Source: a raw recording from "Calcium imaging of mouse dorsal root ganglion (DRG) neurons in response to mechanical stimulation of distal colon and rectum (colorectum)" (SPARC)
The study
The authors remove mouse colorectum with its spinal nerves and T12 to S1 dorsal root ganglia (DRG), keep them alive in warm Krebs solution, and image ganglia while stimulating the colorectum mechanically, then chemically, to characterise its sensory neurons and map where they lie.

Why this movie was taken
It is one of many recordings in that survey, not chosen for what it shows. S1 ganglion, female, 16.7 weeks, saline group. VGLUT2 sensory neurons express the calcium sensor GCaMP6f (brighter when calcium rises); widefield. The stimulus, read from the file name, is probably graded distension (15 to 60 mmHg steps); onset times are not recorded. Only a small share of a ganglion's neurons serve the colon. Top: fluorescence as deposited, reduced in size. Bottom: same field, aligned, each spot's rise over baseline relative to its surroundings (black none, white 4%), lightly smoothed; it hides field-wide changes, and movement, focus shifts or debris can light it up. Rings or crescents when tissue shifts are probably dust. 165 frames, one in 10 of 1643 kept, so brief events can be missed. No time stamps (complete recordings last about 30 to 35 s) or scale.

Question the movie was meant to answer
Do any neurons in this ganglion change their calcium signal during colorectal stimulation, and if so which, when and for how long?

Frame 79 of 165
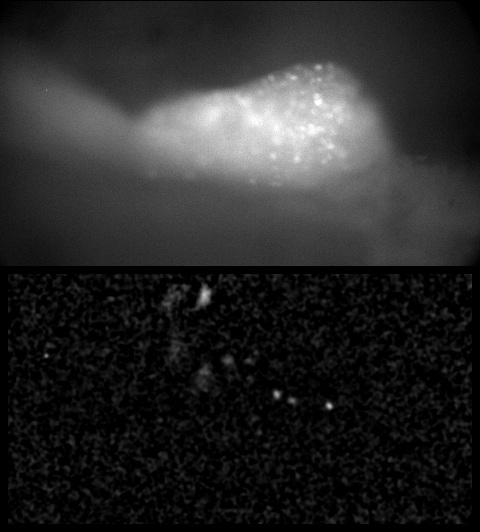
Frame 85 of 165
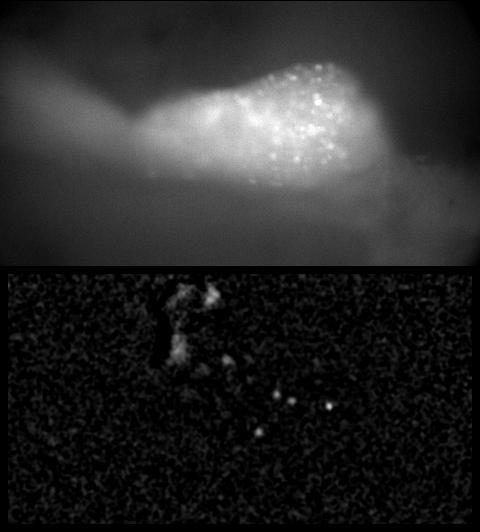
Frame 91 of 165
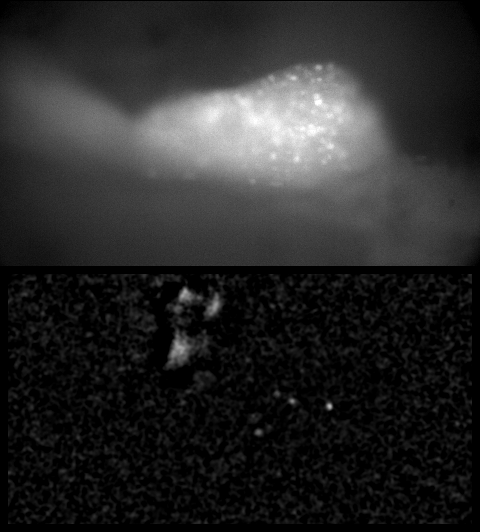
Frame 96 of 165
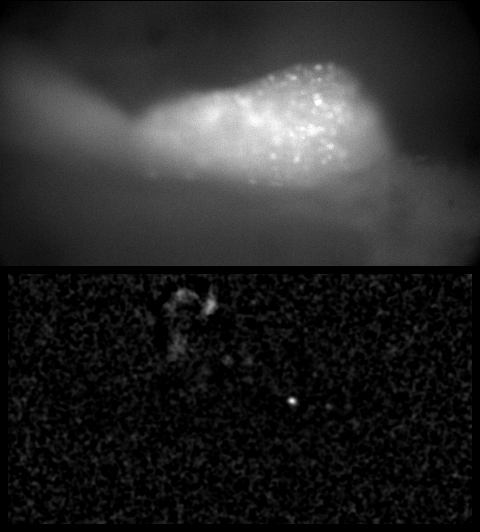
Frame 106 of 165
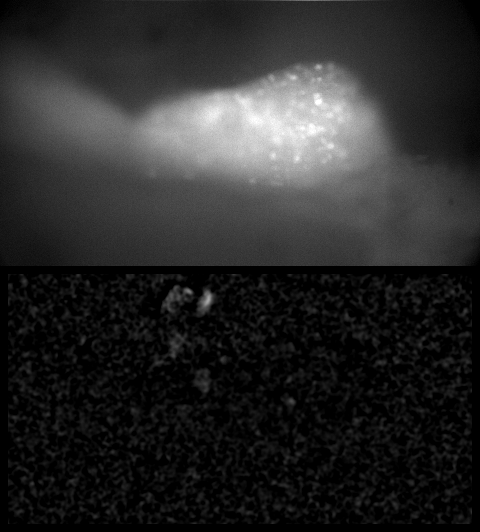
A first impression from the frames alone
Two neighbouring neurons change in opposite directions across the four bouts. Seen: the deeper cell is strong in bout 1 (frames 40-47), clear in bout 2 (79-85), moderate in bout 3 (118-122) and weak in bout 4 (155-165). Its immediate neighbour is not distinct in bout 1, clear in bout 2, faint in bout 3 and becomes one of the brightest spots in bout 4. Within bout 2 the deeper cell also fades while the neighbour persists and then bursts (90-99). Inference: if load rises with each step, the deeper cell loses responsiveness as load grows, which simple threshold coding would not predict. Low- and high-threshold afferents with use-dependent fatigue would explain both trends. Interaction between neighbouring somata is possible but far less supported. A focus drift affecting both similarly should not move adjacent cells in opposite directions, unless they lie at different depths.

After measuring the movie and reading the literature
Steady neuron and bursting neighbour, not opposite trends
Two gut-sensing nerve cells lying near each other behave differently during four gut stimuli: one responds every time, the other fires in irregular bursts, sometimes before any stimulus, and the suggested opposite trends do not repeat in a second recording.

No pressure trace, stimulus times or randomised order exist, so the claim that response falls with load cannot be tested directly. What can be tested is whether two nearby neurons change in opposite directions, and whether that repeats. It does not, in the one usable repeat.

I take the cells to be C (deeper) and D, 16.6 pixels apart, near but not touching. Both are real: raw motion-corrected traces match the processed panel and the rises are compact spots. Sixty-two static cells changed by at most 0.14% on average.

C's mean response over the four bouts is 4.04, 3.93, 2.97 and 3.41%: a fall to bout 3, then partial recovery. The bout 4 to 1 difference lies within random-spot limits. D gives 0.17, 2.08, 0.36 and 4.86%. In bout 4 both rise together (r = 0.89). The reader was right that C fades while D bursts in bout 2.

One measure goes the reader's way. From the level just before each bout, C rises 4.39, 2.42, 3.04 and 1.86%, least in bout 4. C's raw pixels also saturate early, and the unclipped panel leaves bout 4 about a quarter below bout 1. Incomplete decay or mild adaptation can explain this. In lyr1, C recovers in bout 4 by every measure (means 3.08, 2.79, 2.00, 2.82; rises 3.85, 1.19, 1.04, 2.73).

C exceeds random-spot limits in 8 of 8 bouts of two distension movies and in 3 of 3 shear movies, though the bout windows partly come from C. In lyr3 its bout rises exceed them in 0 of 4. D fluctuates beyond all 200 random spots before onset in 2 of 4 movies where it is visible. Its bout rise passes the limit in 5 of 8 bouts, but its peak does so in 8 of 8, so it is not unrelated to the stimulus. Bout locking is significant in main and not in lyr1.

A weaker idea survives: D is largest in bout 4 in 2 of 2 movies (p 0.012, post hoc), which fits a high-threshold unit with ongoing bursts, or slow change in gut tone. Interaction has no consistent support.

The cause of D's bursts is untested: intrinsic firing, gut contraction or after-discharge. The nearest paper, PMC7991386, defines classes that C fits; an earlier paper reports C's profile absent from S1, which one cell does not overturn. Frame skipping and smoothing are unlikely to produce the result; overlap of cells in depth is untested. Ordinary diversity, low interest.

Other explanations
1) D is a high-threshold unit recruited by rising load, with ongoing bursts on top (20%). For: largest in bout 4 in 2 of 2 in-focus distension movies (joint rank p 0.012, post hoc, two movies); lyr3 displacement grows step by step, fitting an ascending order. Against: dip in bout 3 of main; bursts before and between bouts; order confounded with pressure.
2) C loses responsiveness with load or use (10%). For: means fall from bout 1 to 3 in both movies (-1.07 against limit 0.66 in main; -1.08 against 1.13, not significant, in lyr1); rise from the preceding level is smallest in bout 4 of main; saturation hides part of the fall. Against: mean and peak recover in bout 4 in 2 of 2 movies, and lyr1's rise recovers too. lyr3's rise to a later maximum is too weak to count. Mild reversible adaptation remains possible.
3) Focus, motion or processing artefact (<3%). Against: static-cell control; same cells and compact spots in lyr1.
4) Interaction between the somata (<2%). Not directly testable. Whole-trace correlations run from -0.11 to +0.44 in 6 movies, with no consistent reciprocity; r -0.41 in bout 2 of main is the only hint.
5) Slow change in gut tone during the protocol drives D late (not separable from rival 1).

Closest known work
Nearest: PMC7991386 (opened): same preparation, protocol and response classes. C fits muscular-mucosal; D fits no class cleanly because of its pre-onset bursts. Left as new: only this example pair; no new principle.
PMC6513768 (opened at passages): same method, L5-S1, 791 neurons, both sexes, 8.3% in S1. It reports muscular-mucosal units absent from S1; C, one S1 cell, responds to both stimuli. Shear flow may carry distending pressure, so this is a side note and not a contradiction.
PMC6288476 (opened at passages): review; muscular/mucosal afferents respond to distension or contraction and to mucosal distortion; pelvic muscular afferents adapt slowly. Same kind as C.
PMC3791392 (opened at passages): ongoing calcium discharge in mouse spinal afferent endings in the colon under maintained stretch with muscle paralysed; resembles D's ongoing bursts, but in endings, not somata.
PMC9916822, PMC7148261 (not opened): cross-talk in ganglia; not indicated here.

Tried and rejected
Annulus sizes and mean/median: same ordering by mean. Excluding saturated pixels left 1 pixel at C, too noisy to rely on, though it shows a deeper fall; the unclipped lower panel was used, which does clip at D in 8 frames. Focus and motion: rejected with 62 static cells and random spots. Reciprocal interaction: no consistent sign. Steady loss in C: not repeated in lyr1 by mean, peak or rise. In main, rise from the preceding level does favour it.
Could processing or excerpting produce it? One frame in 10 is kept, so brief spikes are lost, but D's bursts span many kept frames. The lower panel is smoothed and locally referenced, but raw traces agree. The fourth bout is truncated, so its late part is unknown; means use the first 14 frames. Widefield projection can stack cells at different depths, so a spot may mix more than one cell; this was not tested. lyr3 movies cannot test D (no baseline contrast). Searches found no matching report among titles and openings.

